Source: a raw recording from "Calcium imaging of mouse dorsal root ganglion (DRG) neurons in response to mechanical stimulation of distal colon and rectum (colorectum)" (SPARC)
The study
The authors image dorsal root ganglia (DRGs, T12 to S1) of mice, ex vivo and still connected to the colorectum, to characterise how colorectal sensory neurons respond to mechanical and chemical stimuli and where they lie.

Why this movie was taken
It is one of many recordings collected to survey these neurons, not chosen for its content. It shows an L5 DRG of mouse 20201009 (saline group) during graded colorectal distension (steps from 15 to 60 mmHg; stimulus read from the file name). VGLUT2 sensory neurons express GCaMP6f (brighter when calcium rises); widefield. Only a small share of a ganglion's neurons serve the colon. Left: fluorescence as deposited, reduced in size. Right: same field, aligned, showing each spot's rise over its baseline relative to its surroundings (black none, white 7%), lightly smoothed in space and time; it hides field-wide changes, and focus shifts, movement or debris can light it up. Rings or crescents there when tissue shifts are probably dust. 175 frames, one in 7 of 1225, so brief events can be missed. No time stamps (complete recordings of the series last about 30 to 35 s); stimulus onsets and scale not recorded.

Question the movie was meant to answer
Do any neurons in this ganglion change fluorescence during colorectal distension, and if so, which, when and where?

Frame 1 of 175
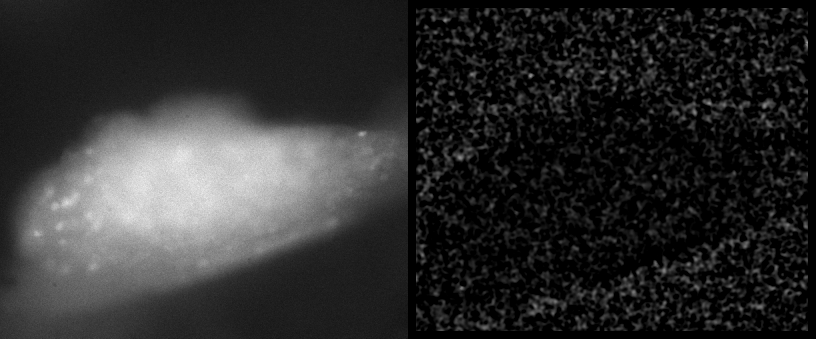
This L5 ganglion houses the cell bodies of sensory neurons, each wrapped by satellite glia and sending one axon branch to the periphery and another to the spinal cord. Most L5 neurons serve the hindlimb; in other mouse work, colorectal afferents concentrate in thoracolumbar and lumbosacral ganglia on either side, so few responders, or none, would be unsurprising here. When distension stretches the gut wall, mechanosensitive endings depolarise and fire. Spikes reaching the ganglion can invade the soma through its stem axon and open voltage-gated calcium channels, and GCaMP6f in the VGLUT2 neurons brightens as it binds that calcium. Stepping pressure from 15 to 60 mmHg tests which neurons are recruited, and whether at low or only at high, potentially noxious, pressures.

For now the ganglion appears to be at rest: the change map holds only fine noise, strongest where the tissue is dim, with no soma-sized rise. The packed neurons merge into a diffuse glow through the thick core, while small bright cells stand out at one tapered end and a few at the other. Their steady brightness probably reflects more indicator, higher resting calcium, or a position nearer focus, and a single frame cannot show activity. Whether distension has begun is unknown.

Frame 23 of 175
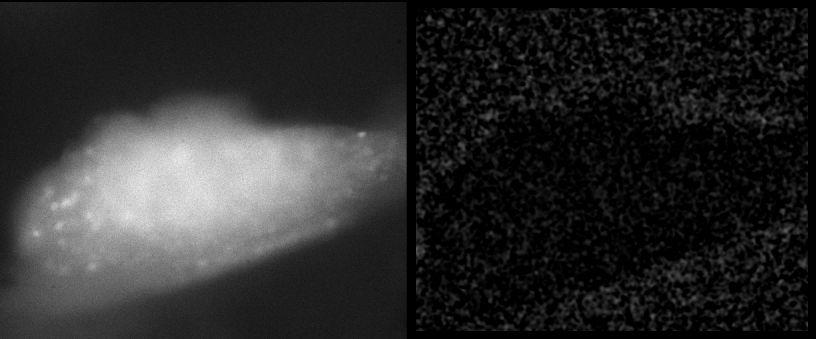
The first thing the colon probably does to this ganglion is pull on it, not excite it. At about frames 8 to 10 (about 1.6 to 2 s if a sampled frame lasts about 0.2 s) the whole ganglion slides by roughly a quarter of a small bright cell's width against dust fixed in the optics, and it is still held there at frame 23. An L5 ganglion of another mouse given the same distension file moves at the same frames, so bath flow or drift is unlikely. The shift is probably the nerve transmitting the first pressure step, presumably 15 mmHg.

No neuron answers it with a lasting calcium rise. The small bright cells at both ends hold their brightness to within about 1%, which supports reading their glow as a standing property and not a burst of firing. The faint haze follows the tissue margin instead of any cell. In sensory somata, sustained firing through a step of several seconds should raise GCaMP6f across many of these frames, so a strongly driven neuron near focus should have shown. One or two spikes, or a cell deep in the glowing core, could still go unseen.

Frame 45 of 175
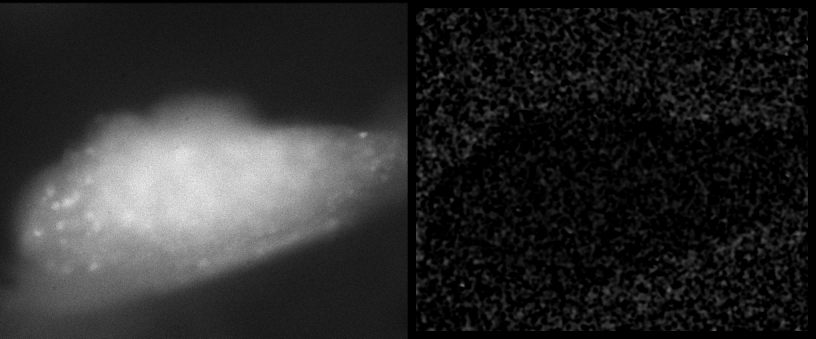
The ganglion relaxes and is then pulled again, farther, while its neurons stay silent. It returns to its starting position at about frame 32, rests there for roughly 1.5 s, and from frame 40 is displaced by about 0.4 of a small cell's width, nearly twice the earlier shift. The earlier displacement lasted about 22 to 24 sampled frames, close to 5 s, and published work with this kind of preparation stepped the colon through 15, 30, 45 and 60 mmHg for 5 s each under computer control (PMC6513768). The likeliest reading is that the first step has ended and the second, 30 mmHg, has begun.

No soma brightens and stays bright at either pressure. The small bright cells at both tapered ends keep their glow to within about 1%, the margin haze takes no cell shape, and the few pinpoints that stay put are smaller than somata and include places off the ganglion, as dust does. Low-threshold muscular afferents respond at 15 mmHg, so if any lie near focus here they are too few or too weakly driven to detect. Higher-threshold afferents would not yet be expected to fire.

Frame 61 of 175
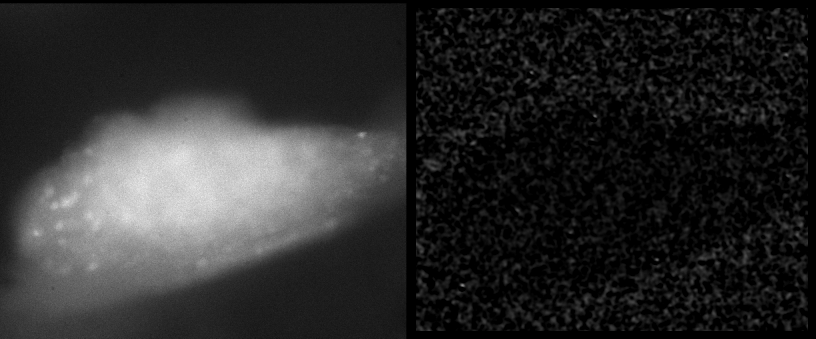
The ganglion is held in its displaced position throughout this stretch, probably still under the second pressure step, and its neurons show no calcium response. The shift of about 0.4 of a small cell's width that began just before this interval neither grows nor relaxes, as expected if the colon is kept at constant pressure and tugs steadily on the attached nerve. No soma brightens and holds across samples, and the small bright cells at both tapered ends keep their glow. A faint patch at the ganglion's margin at frame 61 is too brief and too close to the tissue edge to count as a neuron firing.

A few pinpoints stay put on and off the ganglion. They are smaller than somata and are probably dust, which shows once the tissue has moved relative to it. About 4 s into a held stretch of the gut wall, slowly adapting muscular afferents with thresholds below this pressure should still be firing, so the silence is informative: none near focus is strongly driven. Neurons with higher thresholds remain untested.

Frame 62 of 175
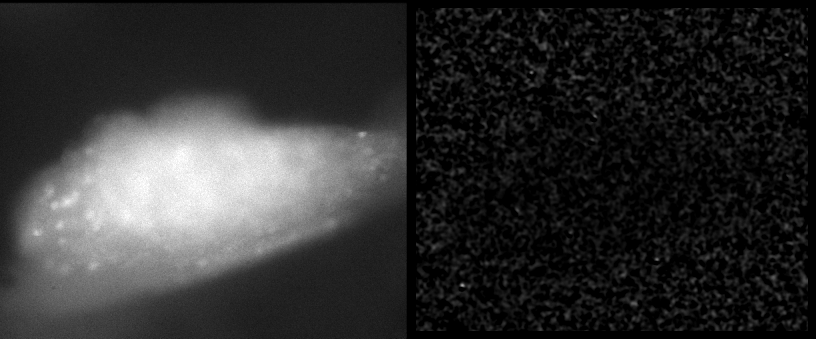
The ganglion brightens as a whole between these two samples, but this is probably not neurons firing. The dense core, the small cells at both tapered ends, the dim margin and even the empty background beside the ganglion all rise together by about 12%, within roughly 0.2 s if the recording has the usual length. Calcium entry could not lift the background by the same proportion as the neurons, so a step in excitation light or exposure is the likeliest cause. Nor does the jump fall at the start of a pressure step: the ganglion has been held displaced for some 4 s and does not move now. Colorectal afferents are a small minority of L5 neurons, so distension should lift scattered somata, each on its own time course.

Relative to their surroundings, the neurons remain silent: the change map, which removes field-wide shifts, gains no soma-sized spot, only the same fixed pinpoints.

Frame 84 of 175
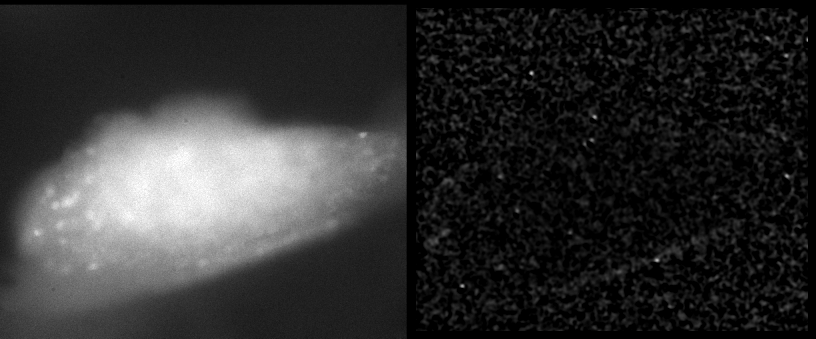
The ganglion is released and then pulled again, farther than before, while its neurons remain silent to nearly halfway through. At frames 64 to 66 it returns to its starting position and rests for about 1.5 s; from frame 73 it is displaced by about 0.6 of a small cell's width and held. This repeats the earlier rhythm with a larger excursion, so it is probably the end of the second step and the arrival of the third, 45 mmHg. The pinpoints off and on the ganglion fade during the rest and return sharper with the pull. The glow along the margins switches sides with the motion, and the late streak is too thin and continuous to be a soma.

In a published survey of this kind of preparation, the few colorectal afferents found in L5 were all high-threshold muscular units (PMC6513768), so this step could recruit them. Yet no soma rises independently of the motion: the small bright cells change by about 2% or less with the displacement, some brighter and some dimmer, as tilting or refocusing tissue would do. The core is as bright at the end as at the last note, so the jump in illumination has persisted.

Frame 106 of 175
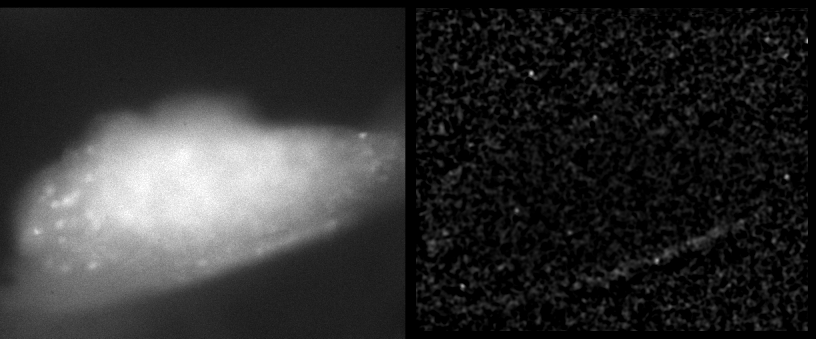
The ganglion goes through another release and the start of another pull, and its neurons still show no convincing calcium response by about three-fifths of the way through. It is held at the third displacement until frame 97, moves back to near its starting position by about frame 99, rests, and is pulled away again from frame 105, faster and farther within two samples than at any earlier onset. The excursions grow in order and recur every 33 sampled frames or so, so the colon's pressure steps are a better explanation than bath flow or drift. The new pull is probably the fourth, 60 mmHg step arriving.

The dust pinpoints and the thin streak along the long margin follow this cycle, vanishing at rest and returning with the pull, the streak at its strongest so far. The faint patches near the small bright cells at one end also come and go with it, so they are not convincing firing. Any high-threshold afferents recruited by the third step were too few, too weakly driven or too deep to detect.

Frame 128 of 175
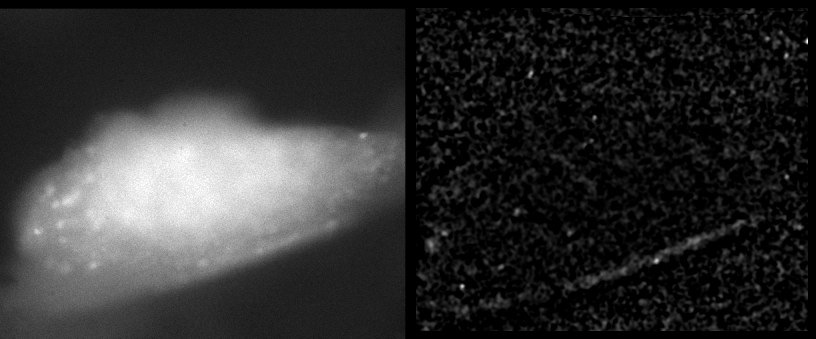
The ganglion is held at its largest displacement, about one small cell's width, probably because the colon is at 60 mmHg, and still no neuron gives a convincing calcium response. Every sample keeps the dust pinpoints and the streak along the long margin, and the position is nearly constant, as a held pressure step would give. The pull also seems to tilt or twist the ganglion: one long margin sharpens while the other blurs.

One faint patch, about the size of a soma, deserves caution at the rim of the tapered end with the many small bright cells. The small bright cell beside it brightens by about 4% over its resting level, more than at the smaller displacements. A distension-sensitive afferent could grade its calcium with pressure in this way. However, other cells at the same end change with it, some up by 1 to 2% and some down by about 1%, and cells at the far end dim by up to 2%, all in step with the displacement. Neurons should not dim when driven, so tilt or refocusing is the likelier cause of both signs. A weak response in the rim cell cannot be excluded under that motion.

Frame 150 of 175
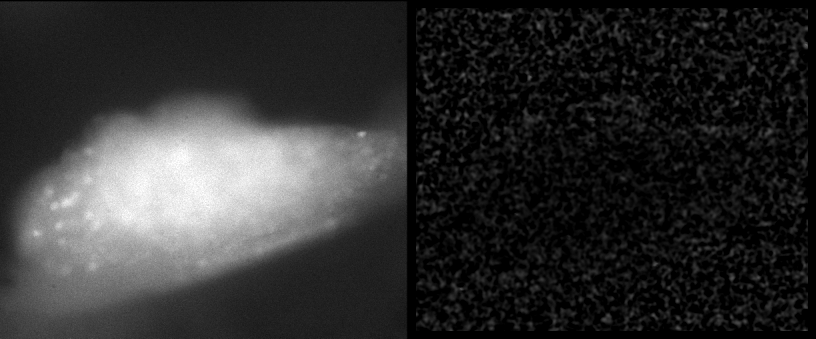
The ganglion is released from its largest displacement, and its neurons remain silent to about six-sevenths of the way through. Between frames 129 and 132, roughly 0.6 s, it slides most of the way back, and the margin streak, the dust pinpoints and the soma-sized patch at the tapered end fade with it. This is probably the end of the 60 mmHg step, after about 5 s. The ganglion does not return fully at first: it stays offset by about a quarter of a small cell's width and creeps back, perhaps as the stretched colon and nerve recoil slowly.

The rim cell beside the patch drops with the motion, with no visible lag or afterglow, while cells that had dimmed recover. Calcium in a driven neuron would also fall when pressure is released, so the timing alone does not exclude firing, but the mirrored recovery favours tissue movement. A weak haze then appears along the opposite margin, and no soma rises above the noise. With motion now low, afferents that kept firing after the step should have been easier to detect, yet none appears.

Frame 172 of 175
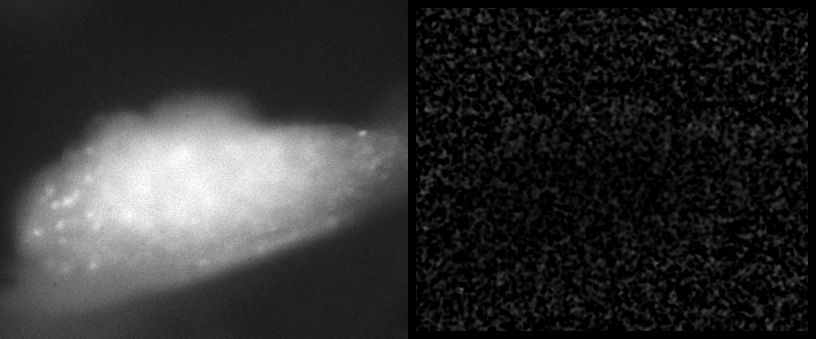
The ganglion's neurons stay silent as the tissue settles, so the movie gives no convincing calcium response in any soma. Over this last stretch the ganglion is near its starting position and drifts the last fraction of a cell's width back to it, as expected with the colon no longer under a pressure step. A weak haze along one margin comes and goes, the opposite streak does not return, and at most a faint pinpoint shows near the end. The small bright cells at both ends keep their glow, which supports a standing property such as high indicator content over firing.

The likeliest reading is that few or no colorectal afferents lie near focus in this L5 ganglion: in a published survey of 791 colorectal afferents in L5 to S1, only 0.9% were in L5 (PMC6513768). The repeated pulls on the ganglion argue that the colon was distended, so failure of the stimulus is a less likely explanation. The result does not show that none responded: weak firing, cells deep in the core, and events falling between samples could all be missed.

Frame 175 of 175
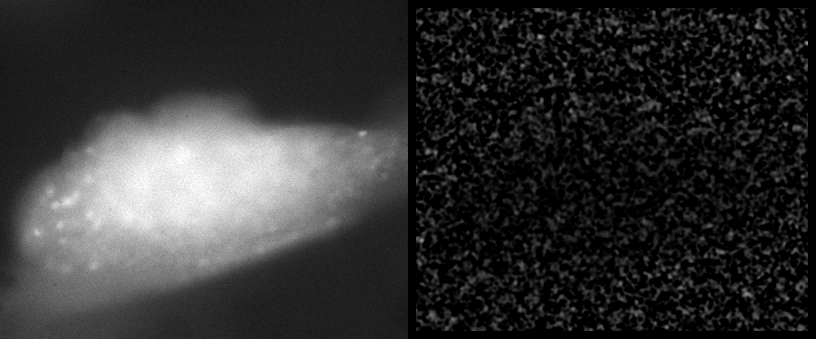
The ganglion's neurons end the recording as they began, with no soma showing a convincing calcium rise. The ganglion is back at its starting position, the small bright cells at both tapered ends keep their glow, and the weak haze along one margin stays diffuse until it is lost in the grain of the final sample. That grain strengthens at once across tissue and empty background alike, so it is not neuronal; smoothing over time probably has fewer frames to average at the end of the recording.

The answer for this ganglion is therefore that no VGLUT2 neuron near focus responded detectably, although the tissue was pulled four times, each time farther, as expected of pressure steps from 15 to 60 mmHg. Sparse colorectal innervation of L5 probably explains this. Weak firing, a small response hidden by the motion, or responders in the thick, blurred core remain possible.

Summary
When distension stretches the gut wall, colorectal sensory endings can fire. Spikes that reach the soma in the ganglion open calcium channels, and GCaMP6f in VGLUT2 neurons brightens. In this L5 ganglion no soma showed a convincing rise. Times assume about 0.2 s per sampled frame. The ganglion was displaced four times, each time farther: at about frames 9 to 31, 40 to 64, 73 to 97 and 105 to 129, by about 0.2, 0.4, 0.6 and 1.1 widths of a small bright cell, returning to or near its starting position between. Each hold lasted about 5 s. The L5 ganglion of another mouse moved at the same frames, so these are probably the 15, 30, 45 and 60 mmHg steps pulling through the nerve. Between frames 61 and 62, within the second hold, tissue and empty background brightened together by about 12% and stayed so, which points to illumination or exposure, not firing. Edge streaks, pinpoints, one soma-sized patch and small changes in the bright cells followed the motion, so they are probably not neuronal calcium signals.

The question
No neuron near focus changed fluorescence convincingly, so there is no responder to place or time. The movie answers the question partly. Frames 1, 61, 150 and 175 show no soma-sized rise in mid-ganglion. Frame 84 shows the pinpoints and margin streak that come with displacement. The strongest candidate is a small bright cell, with a patch beside it, at the rim of the tapered end with many bright cells: it brightened by about 1, 2, 2 and 4% in the four holds. It followed displacement without visible lag while other cells dimmed, so tilt or refocusing is likelier, but a weak graded response is not excluded. Sparse colorectal innervation of L5 probably explains the silence: a survey of 791 colorectal afferents found 0.9% in L5, all high-threshold (PMC6513768). Weak firing, deep cells and events between samples remain possible.

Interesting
1. Small cells at the tapered ends glow above their neighbours throughout. They could hold more GCaMP6f or more resting calcium, or simply lie where the ganglion is thin and in focus. A recording of what looks like the same ganglion at another focus shows sharp somata in the core instead, so focus matters. Optical sectioning with a calcium-independent reference dye, then calcium calibration and staining for subtype markers, would separate these.

2. The ganglion's displacement grows from step to step and could serve as a readout of the stimulus. The colon probably pulls on it through the nerve, which could also stress axons mechanically. I am confident of the movement and its timing, less so of its route. Recording pressure and colon motion together, and anchoring the nerve, would test this.

3. No neuron shows ongoing activity. Estimates for uninjured ganglia imaged in vivo range from about 0.1 to 10% of neurons (PMC11017743), so this could reflect low spontaneous firing, or poor viability or sensitivity. Confidence is low because weak or brief firing would be missed. Longer recordings at every frame, ending with electrical nerve stimulation and high potassium, would show whether these neurons can respond.

